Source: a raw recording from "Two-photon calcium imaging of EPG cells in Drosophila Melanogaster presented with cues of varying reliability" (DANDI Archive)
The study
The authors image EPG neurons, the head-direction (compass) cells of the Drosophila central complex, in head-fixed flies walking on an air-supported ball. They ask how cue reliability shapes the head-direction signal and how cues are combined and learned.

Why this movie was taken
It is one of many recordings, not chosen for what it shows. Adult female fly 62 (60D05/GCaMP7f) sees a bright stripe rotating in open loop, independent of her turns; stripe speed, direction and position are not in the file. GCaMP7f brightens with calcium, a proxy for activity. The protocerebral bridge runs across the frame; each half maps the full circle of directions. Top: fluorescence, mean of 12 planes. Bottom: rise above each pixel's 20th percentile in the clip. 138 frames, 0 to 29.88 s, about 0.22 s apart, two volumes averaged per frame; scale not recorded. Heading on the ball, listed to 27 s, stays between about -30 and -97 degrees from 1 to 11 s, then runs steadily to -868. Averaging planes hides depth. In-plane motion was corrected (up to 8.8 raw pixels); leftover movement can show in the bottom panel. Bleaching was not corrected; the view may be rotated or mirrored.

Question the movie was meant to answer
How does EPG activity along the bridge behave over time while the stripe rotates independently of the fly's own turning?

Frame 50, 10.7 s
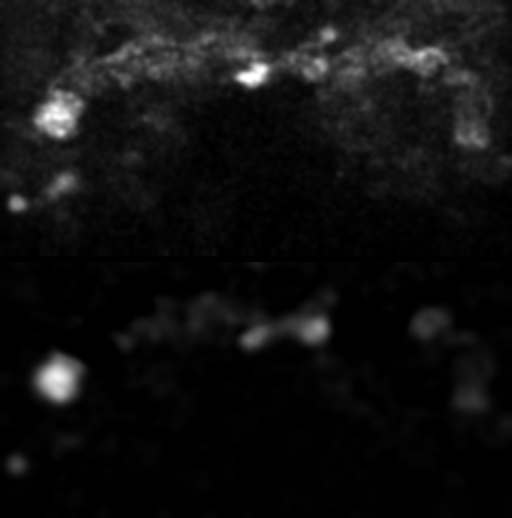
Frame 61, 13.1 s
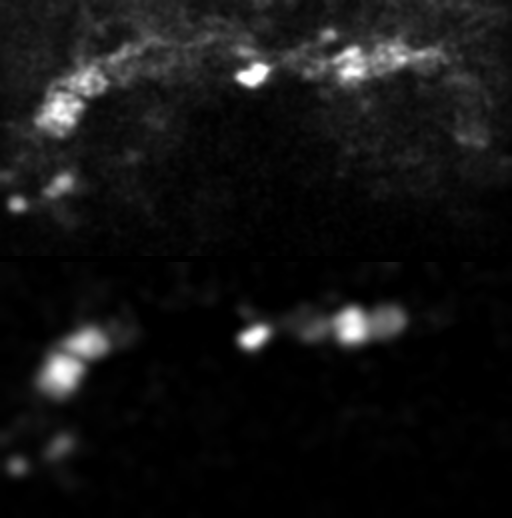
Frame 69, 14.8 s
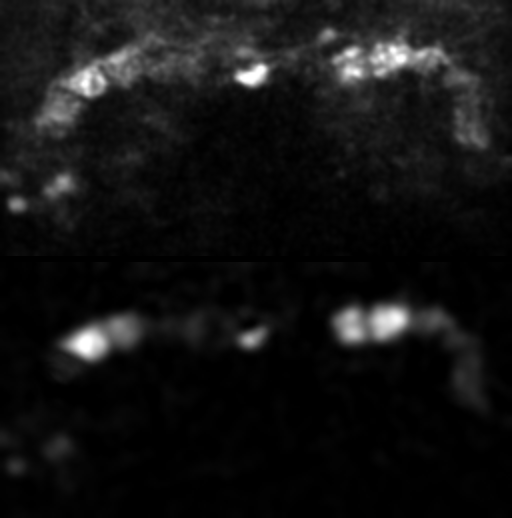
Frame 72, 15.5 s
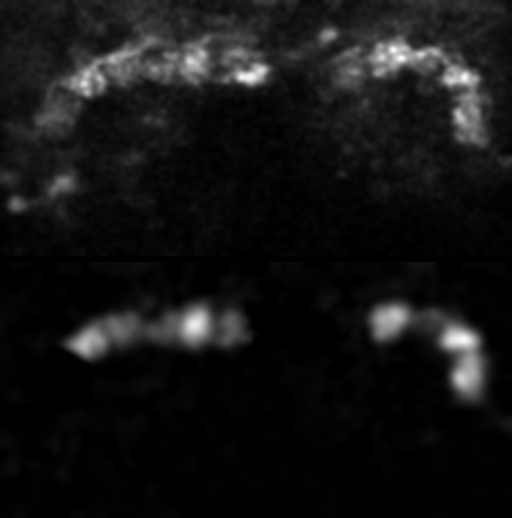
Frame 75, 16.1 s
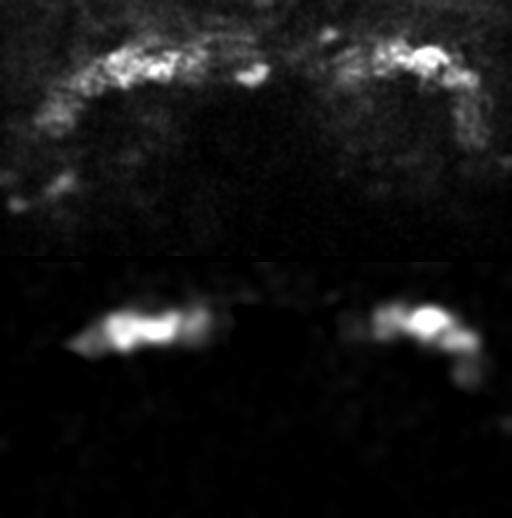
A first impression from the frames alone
The bump is nearly pinned while the fly turns about two full circles, perhaps because two velocity cues cancel. Seen with listed heading: from 10.7 to 14.8 s the bump moves forward about 95 degrees for about 115 degrees of turning, but over the next 12 s it gains only about 50 degrees net while she turns about 675. Brief backslips interrupt it. Inference: if the stripe's drive sweeps backward at about 61 degrees per second (one turn per 5.9 s) and her turning, near 50 degrees per second on average, pushes forward, the cues roughly cancel. Turning with a rotating stripe is what a stripe-following or optomotor response would give, so her own behaviour may create the conflict that stalls her compass. Strong visual anchoring or low self-motion gain could also explain the stall.

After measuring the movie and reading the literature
Compass bump swings and splits, not simply pinned
While this fly turned about two full circles, its compass activity stayed mostly in one part of the map but kept swinging and splitting in two, so the movie cannot show whether the compass stalled or went round one extra turn.

The decisive test could not be run: the stripe's position and direction are not recorded, and heading is listed once a second. What follows is one fly, in one 30 s clip and a second clip of the same fly.

The fly's compass cells carry a bump of activity that should move round the bridge as she turns. The first reader saw it hardly advance during two circles of turning and proposed that a backward stripe and forward self-motion cancelled.

Seen: after 10.7 s the bump spends 78% of frames within 200 degrees of the ring, and the bridge halves agree to about 8 degrees. But it is not pinned. It swings over about 150 degrees, recurring near 5.7, 11.8 and 17.7 s. The periodicity beats surrogates only if 62 degrees per second is fixed beforehand; an open search gives p 0.07-0.20. A 60 degree-per-second stripe is in the Methods list, but the link is inferred.

The net gain of 50 degrees is fragile: 126 of 180 analysis variants give it and 54 give one turn more. At 27.7-29.3 s one peak fades as another grows and neither route between is well lit; at 16.6-18.5 s the backward route is brighter, supporting the first reader there. Two well-separated peaks occur in 28 of 138 frames here, 22 of 138 in the fly's other movie, and 6-9 of 138 in three movies of two other flies, at every threshold tried.

I expected the stripe to recapture the bump once per revolution. It does not hold: 12 two-peaked events are not locked to the 5.8 s cycle (p 0.49).

Cancellation gets mixed support. A backward run at 7-9 s and a backward drift during fast turning favour it. Larger forward power and an early forward sweep with little turning go against it. Self-motion gain is indistinguishable from zero and from 0.4, and phase models do not fix the stripe's direction.

Imaging could contribute. Averaging 12 planes hides depth, and two-volume averaging with slow GCaMP7f decay can leave an old peak beside a new one. It is unlikely to explain everything, since faster-moving bumps in other flies show few such frames. In-plane motion is excluded. The 30 s excerpt gives only five cycles.

The nearest paper opened, PMC9729112, reports that the bump often fails to follow an open-loop stripe, probably through conflict with self-motion. Weak anchoring of fly 62 is my best reading. What is left as new is small: a single-fly example of split activity under these conditions.

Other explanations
1. Cancellation of backward stripe drive by forward self-motion (first reader), about 20%. FOR: backward run near 60 deg/s at 7-9 s; backward drift at 15.7-17 s while she turns forward fast. AGAINST: forward power at 62 deg/s exceeds backward (0.276 v 0.164); from 0.4 to 6.5 s the PVA advanced about 325 deg while heading hardly changed after 1 s, and the forward route was the more lit at 4.6-6.6 s (0.49 v 0.17); no stripe-phase bin flows backward in most cycles by more than a few deg/s on average.
2. Stripe rotating forward, adding to self-motion, about 10%. FOR: that power ratio and early sweep. AGAINST: no speed-up during fast turning.
3. One extra forward turn with ordinary self-motion gain, about 10%. FOR: 54 of 180 variants; phase models with gain near 1 fit at several speeds. AGAINST: forward route dim at 16.6-18.5 s (0.24).
4. Imaging, about 5%: slow GCaMP7f decay plus two-volume averaging could leave an old peak glowing beside a new one, so some two-peaked frames may be fast slides. AGAINST: faster-rotating bumps (about 93 and 190 deg/s) in the other flies give only 6-9 such frames.
Stripe direction is not identifiable: phase models at +55, +40 and +75 deg/s beat those at +62 and -62.

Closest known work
PMC9729112 (opened, passages), the nearest: stripe rotated in open loop at about 18 deg/s; the EPG bump "often... did not track the cue accurately, probably because the imposed rotation of the cue conflicts with the fly's internal self-motion signals". Same: open-loop stripe, poor tracking, same proposed conflict. Differs: slower cue, dopamine question. Left as new: only a one-fly example of two-peaked activity during such trials, not described in the passages I read.
PMC12321575 (opened): source paper; inverted-gain conflict in closed loop.
PMC11365315 (opened, passages): model with averaging for small conflicts and winner-take-all for large ones; simulation only.
PMC5440168 (opened, passages): EPG/P-EN velocity integration, closed loop or darkness.
PMC12724720 and PMC9286743: seen in search only, not opened.

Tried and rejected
Once-per-revolution recapture: rejected, 12 events not phase-locked (p 0.49). Period search without a preset speed: not significant (p 0.07-0.20). Regression of bump velocity on turning and stripe phase: all intervals include zero. Phase-model test of stripe direction: off-speed models fit better. Rotating-frame power: both directions substantial, about 6:1 in flies that track. Folding at 5.8 s: the apparent backward limb did not survive the per-cycle flow test. In-plane motion, saturation, repeated frames: excluded. Not possible here: stripe trace, full-rate heading, single planes, darkness trials. Searches 19, 20, 22, 23, 25, 30 and 31 found nothing closer.

